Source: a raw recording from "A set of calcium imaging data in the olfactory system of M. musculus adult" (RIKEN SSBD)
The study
In vivo two-photon GCaMP imaging (GCaMP variant not recorded) at several levels of the adult mouse olfactory system, comparing activity during nasal airflow (natural breathing, artificial sniffing or continuous flow) and during odors at several dilutions.

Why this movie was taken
It is one trial of many, with octylamine 1:100 under periodic airflow, one artificial sniff per 0.6 s; the collection also has continuous-airflow trials. Odor, dilution and airflow are inferred from file labels (airflow also from the series' signals). The tissue is olfactory bulb, mitral/tufted cells, inferred to be their dendrites in glomeruli. Both panels show the same 509 x 24 µm strip, 0.66 µm per pixel. Top: gray fluorescence, lightly smoothed. Bottom: dF/F against the mean of 47-52 s, 4 µm blur: black no change, red +30%, yellow +80%, white +150% or more, blue -25%, cyan -50%. 207 frames, 0.106 s apart, each the mean of 3 scans, covering 47.0-68.8 s of a 76 s recording. Stimulus times are not recorded; odor onset at about 54 s is inferred from sampled trials of this series, and the end is unknown. Motion and bleaching are uncorrected, and detector offset is not subtracted.

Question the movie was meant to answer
Does mitral/tufted fluorescence change around the odor and with the sniff cycle, and if so where along the strip, when and in which direction?

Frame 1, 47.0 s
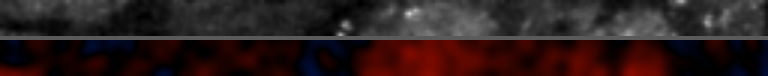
In the olfactory bulb, sensory neurons expressing the same receptor converge on one glomerulus and release glutamate onto the tufts of mitral and tufted cells, while local interneurons inhibit both sides of that synapse. Depolarised tufts admit calcium through voltage-gated channels and NMDA receptors, and GCaMP brightens as it binds that calcium, smearing spikes over a few hundred milliseconds. Each artificial sniff delivers a pulse of air to the nose; in other work, airflow alone can drive sensory neurons, partly through mechanosensitivity (PMC8007577). The trial asks how octylamine, an amine probably detected by only some glomeruli, changes this rhythm by excitation or inhibition.

The odor is probably still about 7 s away, yet the dendrites are not uniformly at rest. Two broad, bright patches of neuropil, probably separate glomerular tufts, sit roughly 10–15% above their own pre-odor mean, while the dimmer tissue along the other half and at the near end stays close to baseline, with weak mixed deviations. The restriction to these patches argues for activity in particular tufts, probably a sniff-driven calcium peak, though one frame cannot separate that from spontaneous activity, a slow decline or focus shift. The small brightest spots may be dendrites or somata; they show no comparable isolated rise.

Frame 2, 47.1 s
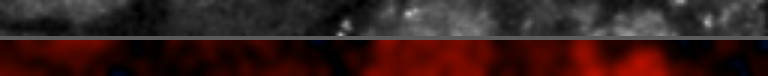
The tufts do not all move together over this tenth of a second. The farther of the two active patches climbs to about 18% above its pre-odor mean, while the nearer one holds at roughly 13%. Tissue at the opposite end of the strip, at baseline a frame ago, now sits about 9% up, mostly within the moderately bright neuropil there, which could be a third glomerular tuft. The dim stretch between stays near baseline.

If these are sniff-driven calcium rises, the tufts are probably reaching their peaks at different phases of one air pulse; in other work, mitral and tufted cells of different glomeruli lock to different sniff phases, shaped by input strength and local inhibition. A single step this small could also be noise or slight tissue movement, so a repeat about 0.6 s later is the test.

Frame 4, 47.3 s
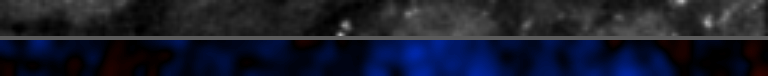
The active tufts are now in the falling half of a calcium cycle. Over about 0.2 s, both go from roughly 13–18% above their pre-odor mean to about 7–10% below it. The nearer tuft passes through its mean slightly ahead of the farther one in this cycle. The neuropil at the opposite end falls less and later, to just below baseline.

Probably the air pulse has ended, glutamate release has dropped and local inhibition has helped stop firing, so pumps and exchangers clear calcium from thin dendrites and GCaMP releases it. Dipping below the mean need not signify active inhibition, because that mean averages sniff peaks and troughs.

A fall this quick makes the slow decline I raised earlier unlikely. Several small bright spots outside the tufts stay sharp and in place, which argues against a large focus shift, but tissue pulsation is not excluded.

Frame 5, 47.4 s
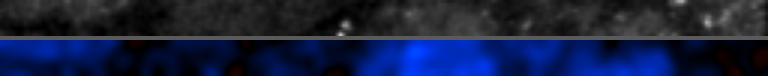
The mitral/tufted dendrites are still losing calcium, a little more slowly. The tuft near mid-strip sinks from about 10% to 20% below its pre-odor mean, and the other strong tuft from about 8% to 16% below. That step is roughly two-thirds to three-quarters of the average pace of the preceding drop, as expected if glutamate-driven calcium entry has largely stopped and pumps are now clearing what remains while GCaMP unbinds. Continued inhibition by local interneurons could help keep the tufts silent, but fluorescence alone cannot show it.

The neuropil at the opposite end, around baseline a moment ago, has now followed to about 13% below, supporting a later, shallower cycle in a probable third tuft. The dim tissue between changes little and the small bright spots hold their places, so a strip-wide loss of signal is unlikely.

About 0.3 s separates peak from this low, roughly half a sniff period. The decisive test remains a recovery with the next air pulse.

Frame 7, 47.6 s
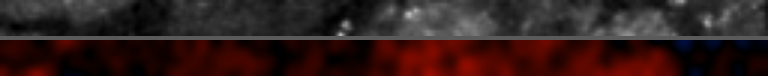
The tufts refill with calcium about 0.6 s after their last peak, which is the recovery the sniff-rhythm idea predicted. The mid-strip tuft goes from about 20% below its pre-odor mean to baseline in 0.1 s, then to about 13% above. The farther strong tuft does the same in the same frames, from 16% below to 12% above, so the two are nearly synchronous here.

Probably a new air pulse has driven sensory axons to release glutamate, and the depolarised tufts admit calcium faster than pumps can remove it. The neuropil at the opposite end is still partly below its mean midway through and is only weakly raised now, again late and shallow.

The dim stretch joins in weakly, from about 4% below to 5% above, in step with the strong tufts; light spread from brighter tissue could contribute to a change this small. A small bright spot at the mid-strip tuft's edge brightens with it, probably a dendritic branch, whereas tissue beyond the farther tuft barely changes. That argues against a strip-wide brightness artifact, though one repeat cannot exclude pulsation.

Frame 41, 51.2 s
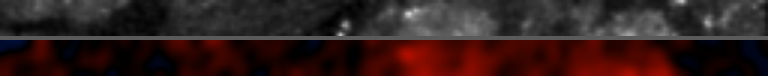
Six sniff periods after the last note, the tufts are back at the same point in their calcium cycle, at about 14% above their mean in both strong tufts. Trough and peak match the first cycle, so the rhythm looks stable before the odor, without obvious adaptation or bleaching. This supports locking to the air pulse. In a continuous-airflow trial of the same tissue the 0.6 s rhythm is absent before odor, and here the strip shows no measurable sideways movement with the cycle, so heartbeat or sliding tissue is an unlikely cause; small airflow-linked focus shifts remain possible.

Calcium climbs from roughly 17–20% below the mean to this peak in about 0.2 s, whereas the preceding fall took about 0.3 s. That fits brisk glutamate-driven entry followed by slower clearance and GCaMP unbinding. The bright spot on the mid-strip tuft rises slightly before its surroundings, perhaps an early-recruited branch.

The opposite-end neuropil stays near its trough while the strong tufts are already close to baseline, confirming its lag, about 0.05 s on average. Its trough reaches about 16% below, nearly as deep as theirs. The dim stretch swings by only 4–5%, in phase with the strong tufts.

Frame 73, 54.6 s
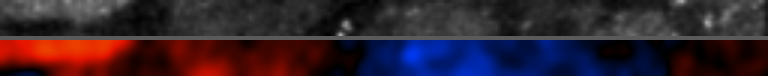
The neuropil at the opposite end, probably a third glomerular tuft, breaks out of the sniff rhythm with a rapid calcium influx, most likely the first response to octylamine. It ran late in the preceding cycle and was falling below its mean, yet it now jumps from about 6% below to about 35% above in a single 0.1 s step, well beyond its earlier peaks of 5–14%. The dim stretch beside it rises about 10%. Its lateness was therefore not a fixed property.

Probably, octylamine-sensitive axons release a strong burst of glutamate there. The early rise could be a strongly driven tuft responding sooner to a new pulse, as in other work, or a delayed response to odor inhaled one sniff earlier.

The mid-strip tuft stays about 15% below its mean, close to its usual trough, and the other strong tuft only about 4% below, already refilling, so neither yet shows inhibition. Opposite changes in neighbouring tissue, with small bright spots in place, argue against movement or a strip-wide artifact.

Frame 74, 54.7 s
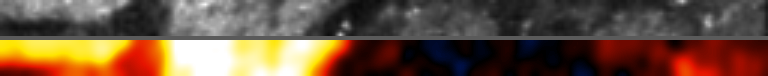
The stretch I called dim is now the most strongly driven tissue in the strip, so it is probably a quiet fourth glomerular tuft that octylamine excites. In 0.1 s it goes from about 10% above its pre-odor mean to roughly 140%, and past 150% in parts. Its low resting calcium enlarges that percentage, but the raw fluorescence rises clearly too. The opposite-end tuft, which started first, more than doubles to about 90%, so the late starter has overtaken it. Neuropil at the far end, beyond the second strong tuft, also jumps by about 15–20%; it had no clear sniff rhythm before, so a fifth, weakly driven territory probably joins the response.

The two strongly driven tufts are separated by a narrow darker band that rises much less, as expected for tissue between glomeruli. Each tuft probably receives its own burst of glutamate from octylamine-sensitive axons, with spiking and voltage-gated calcium entry steepening the rise.

The mid-strip tuft climbs from about 15% below its mean to roughly baseline, much like its usual refill, and its neighbour does likewise. The air pulse therefore still drives them, with no sign yet of lateral suppression.

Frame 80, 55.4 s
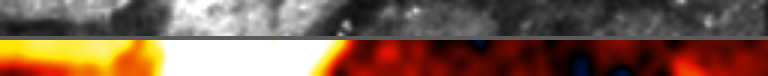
The octylamine-driven tufts now follow the sniff rhythm on top of a raised calcium level. The opposite-end tuft peaks near 95% above its pre-odor mean, falls to roughly 37% over about 0.3 s, then rebounds to about 90% in 0.1 s with the next probable air pulse. The fourth tuft's raw fluorescence dips and recovers in step, from an estimated 240% down to about 145%. The far-end neuropil cycles with them between about 7% and 23%. Each sniff probably renews glutamate release before calcium clears, with persistent receptor drive possibly adding to the plateau.

Timing has reversed. The opposite-end tuft, formerly late, now runs up to one frame ahead of the mid-strip tuft and refills with a much larger step, consistent with stronger input advancing its phase.

The mid-strip tuft still peaks near its usual 15%, but its trough is now only slightly below the mean, perhaps from weak odor drive or stray light. The other strong tuft still falls about 13% below, close to its usual trough, and its peak looks weaker, near 7%. Local inhibition could explain that, but one cycle is thin evidence.

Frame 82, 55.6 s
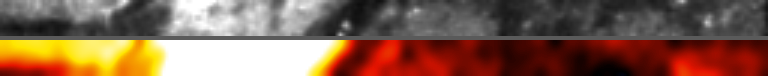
The octylamine-driven tufts pass through the crest of another sniff cycle, and the two strong pre-odor tufts ride on the same pulse. The opposite-end tuft edges up to about 100% above its pre-odor mean, then starts down, while the mid-strip tuft climbs from about 11% to 17–19% and is still near there. This repeats the new order, with the more strongly driven tuft turning down slightly first.

The other strong tuft reaches about 12%, stronger than in the first odor cycle and back within its pre-odor range of roughly 9–18%, and parts of it are already near baseline. Its weak first peak was therefore brief, which weakens the case for lateral inhibition from the strongly driven glomeruli; altered sensory input or ordinary variation would do as well.

Tissue beyond it stays raised by about 20%, probably weakly driven by octylamine itself. The fourth tuft reaches the highest level so far, an estimated 260%, so octylamine drive is not yet adapting.

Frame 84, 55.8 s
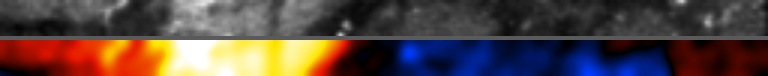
All the tufts now lose calcium together as the air pulse probably ends, so octylamine has raised the level of the sniff cycle in the driven tufts without abolishing it. The opposite-end tuft drops from about 85% above its pre-odor mean to roughly 28% in 0.2 s, and the fourth tuft to about 125%, its raw fluorescence visibly dimming. Reduced glutamate release, with pumps clearing calcium, would explain this. The far-end neuropil falls in step, from about 18% to 7% above its mean.

The other strong tuft is first to pass below its mean, one frame before the mid-strip tuft. It reaches about 12% below, no deeper than its usual trough, so any lateral inhibition is not deepening the trough.

The mid-strip tuft falls to about 11% below, deeper than one cycle ago but still short of its pre-odor 15–20%, so the lifted trough is fading rather than absent. The spot on its edge, probably a branch, leads the fall, as it led an earlier rise.

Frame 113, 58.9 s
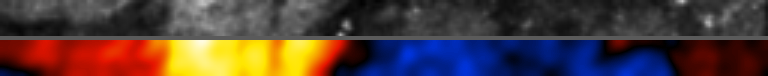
The octylamine response is still held about 4 s after it began, but it has run down gradually, sniff by sniff, while modulation stays strong. The opposite-end tuft's crests slide from 97% to about 75% above its pre-odor mean and its troughs from 28% to about 20%. The fourth tuft's crests ease from an estimated 240% to 210%, its troughs from about 125% to 90%. Receptor adaptation, reduced glutamate release or growing inhibition could explain this partial decline. The far-end neuropil hardly declines, still cresting near 19%.

The mid-strip tuft runs down too, its peaks falling from about 15% to 8% while its troughs return to their pre-odor 17–19% below. Its neighbour loses less, from about 14% to 10%, with unchanged troughs near 13% below. Bleaching alone should deepen the troughs as well, so weaker sniff-driven calcium entry is more likely, perhaps through lateral inhibition.

The mid-strip tuft now falls slightly before its neighbour, so the early shortening I noted there was not a lasting selective effect. The opposite-end tuft crests together with the mid-strip tuft, so its earlier lead has also faded, consistent with weakening drive.

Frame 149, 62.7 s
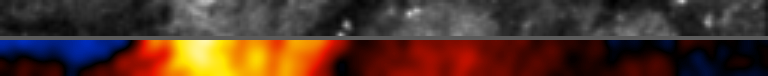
Octylamine drive stops and the tufts swap roles. After a tenth sniff-locked crest at about 60.3 s the expected next refill never comes: the opposite-end tuft falls from 70% above its pre-odor mean straight through it to 25% below by 61.2 s, the far-end neuropil returns to its mean, and the fourth tuft drops from an estimated 210% to about 45%. Odor delivery probably ended near 60.5 s, after about 6 s.

On the very next air pulse the two strong pre-odor tufts rebound together to about 47–50% above their means at 60.9 s, roughly three times their usual peak. The mid-strip tuft's later crests decay, 33%, 25%, then 18% at 62.7 s; its neighbour is back near 6% by 62.0 s. Their peaks had sagged during the odor, so this looks like release from inhibition or fading of a suppressed input. In other work, glomeruli suppressed during odor can rebound at offset while excited ones fall silent (PMC13066794).

The opposite-end tuft stays silent, 20–29% below its mean, until small refills return after about 62 s. Inhibition, afterhyperpolarization or exhausted sensory input could cause this; in other work suppressed mitral/tufted calcium usually accompanies reduced glutamate (PMC8059884).

The fourth tuft starts to regrow within a second, swinging between about 70% and 105–120% by 62.5–63 s. It now crests near the mid-strip tuft's troughs, almost half a cycle out of step.

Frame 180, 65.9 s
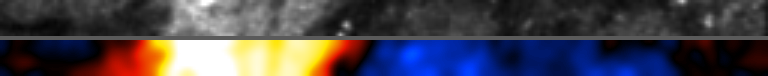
The opposite-end tuft comes out of suppression step by step. Its sniff crests rise from about 11% below its pre-odor mean at 62.7 s through the mean at 63.3 s to about 24% above at 65.7 s, and its troughs recover from about 25% to 11% below. Its refill now comes 0.06–0.07 s after the mid-strip tuft's, so its pre-odor lag is back. Its suppression was therefore reversible, as expected if inhibition, afterhyperpolarization or receptor adaptation wore off; bleaching cannot explain it.

The fourth tuft strengthens in parallel, its crests growing from about 120% to 140% and its troughs from about 70% to 90%. It still crests while its neighbours are near their troughs. Lingering odor, persistent firing or delayed input could sustain it.

The mid-strip tuft's rebound keeps draining away: its peaks shrink from 18% to about 4–6%, below their pre-odor size, while its troughs stay near 20% below. Its neighbour holds peaks of about 5–12%. The fading peaks beside a strengthening fourth tuft would fit lateral inhibition, but a rebound simply running down would look the same.

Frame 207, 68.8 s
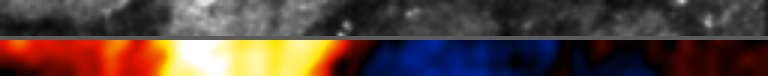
The octylamine response has split into different aftermaths. The fourth tuft is still strongly driven some 14 s after the response began and about 8 s after the drive stopped, swinging from about 88% to 150% above its pre-odor mean, a level it has held since 66.6 s. It crests as the mid-strip tuft bottoms out and dips as that tuft refills, so the phase reversal is stable. Persistent firing or lingering odor, with delayed input or inhibition timed to each air pulse, could explain this.

The opposite-end tuft now swings from about 7% below its mean to 28% above, so sniff-driven calcium entry has more than recovered from suppression, perhaps as a modest rebound. Its crest trails the mid-strip tuft's by about one frame, twice its pre-odor lag.

The mid-strip tuft's crests have slid from about 6% above its mean to just below it, with troughs near 20–23% below. Its neighbour still peaks about 7% above. Bleaching should lower troughs as much, so weaker input or inhibition is likelier. However, the fourth tuft has stopped strengthening, and the recovered tuft lies beside it, so any lateral inhibition must be selective rather than simply spread by proximity; in other work, strong lateral inhibition comes from a scattered handful of glomeruli (PMC6367436).

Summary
Sensory axons excite mitral/tufted tufts in glomeruli, local interneurons restrain them, and GCaMP reports the resulting calcium. Before odor (47.0–54.5 s), two strong tufts cycled almost together every 0.6 s, between about 13–20% below and 10–18% above their mean. The opposite-end tuft cycled about 0.05 s later, and a fourth by only 4–5%.

At 54.6–54.7 s, octylamine probably triggered strong glutamate release. The opposite-end tuft rose to 90–100% and the quiet fourth tuft to an estimated 260%; neuropil at the far end rose about 20%. All carried ten sniff-locked crests, the two strongly driven tufts running down gradually.

Near 60.5 s the drive stopped, probably odor offset. The opposite-end tuft sank to 25–29% below its mean and the fourth to about 45% above. On the next air pulse the two strong pre-odor tufts rebounded to about 50%, then decayed. By 68.8 s the opposite-end tuft peaked at 28%, the fourth had regrown to 150% in nearly opposite phase, and the mid-strip tuft no longer reached its mean at its crests.

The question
Yes. Fluorescence changes around the odor in both directions: the opposite-end, fourth and far-end territories rise from 54.6–54.7 s until about 60.5 s. The mid-strip tuft's sniff peaks sag from 14% to 3%, its neighbour's less. At offset the pattern inverts, with rebound in the strong tufts (60.8–61.0 s) and suppression of the opposite-end tuft until about 63–65 s. The repeat trial shows the same sequence.

Sniff-period modulation is clear before, during and after odor. In a continuous-airflow trial of the same tissue the rhythm is absent before odor, so it depends on the air pulses; sideways tissue movement at that period was negligible, though focus shifts are not excluded. During odor, that trial also pulses at 0.6 s, so odor pulses as well as airflow could pace the driven tufts. Stimulus times and absolute sniff phase are not recorded, and glomerular identities are inferred.

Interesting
1. The offset rebound depends on the air pulse: about 50% in both periodic trials, but only about 9% in the mid-strip tuft under continuous flow. During odor, that tuft dips as the driven tufts rise under continuous flow, yet rises with them under sniffing. Odor-driven inhibition, unmasked when it ends, would fit; other work finds similar inverted post-odor activity (PMC13066794). I am confident of the rebound, unsure of the mechanism. Block GABA receptors locally and vary odor duration.

2. After offset the fourth tuft regrows and crests about 0.26 s away from its neighbours in every cycle; under continuous flow it stays high without the rhythm. Air pulses may therefore briefly suppress a persistent drive, or add a delayed one. The phase is certain, the cause a guess. Measure odor concentration and sensory-axon calcium together to exclude lingering odor.

3. The two strongly driven tufts diverge: one is silenced for seconds, the other persists. Different sensory input could suffice, since suppressed mitral/tufted calcium usually accompanies reduced glutamate (PMC8059884). The divergence is clear and repeats. Image glutamate and calcium in the same tufts across dilutions.

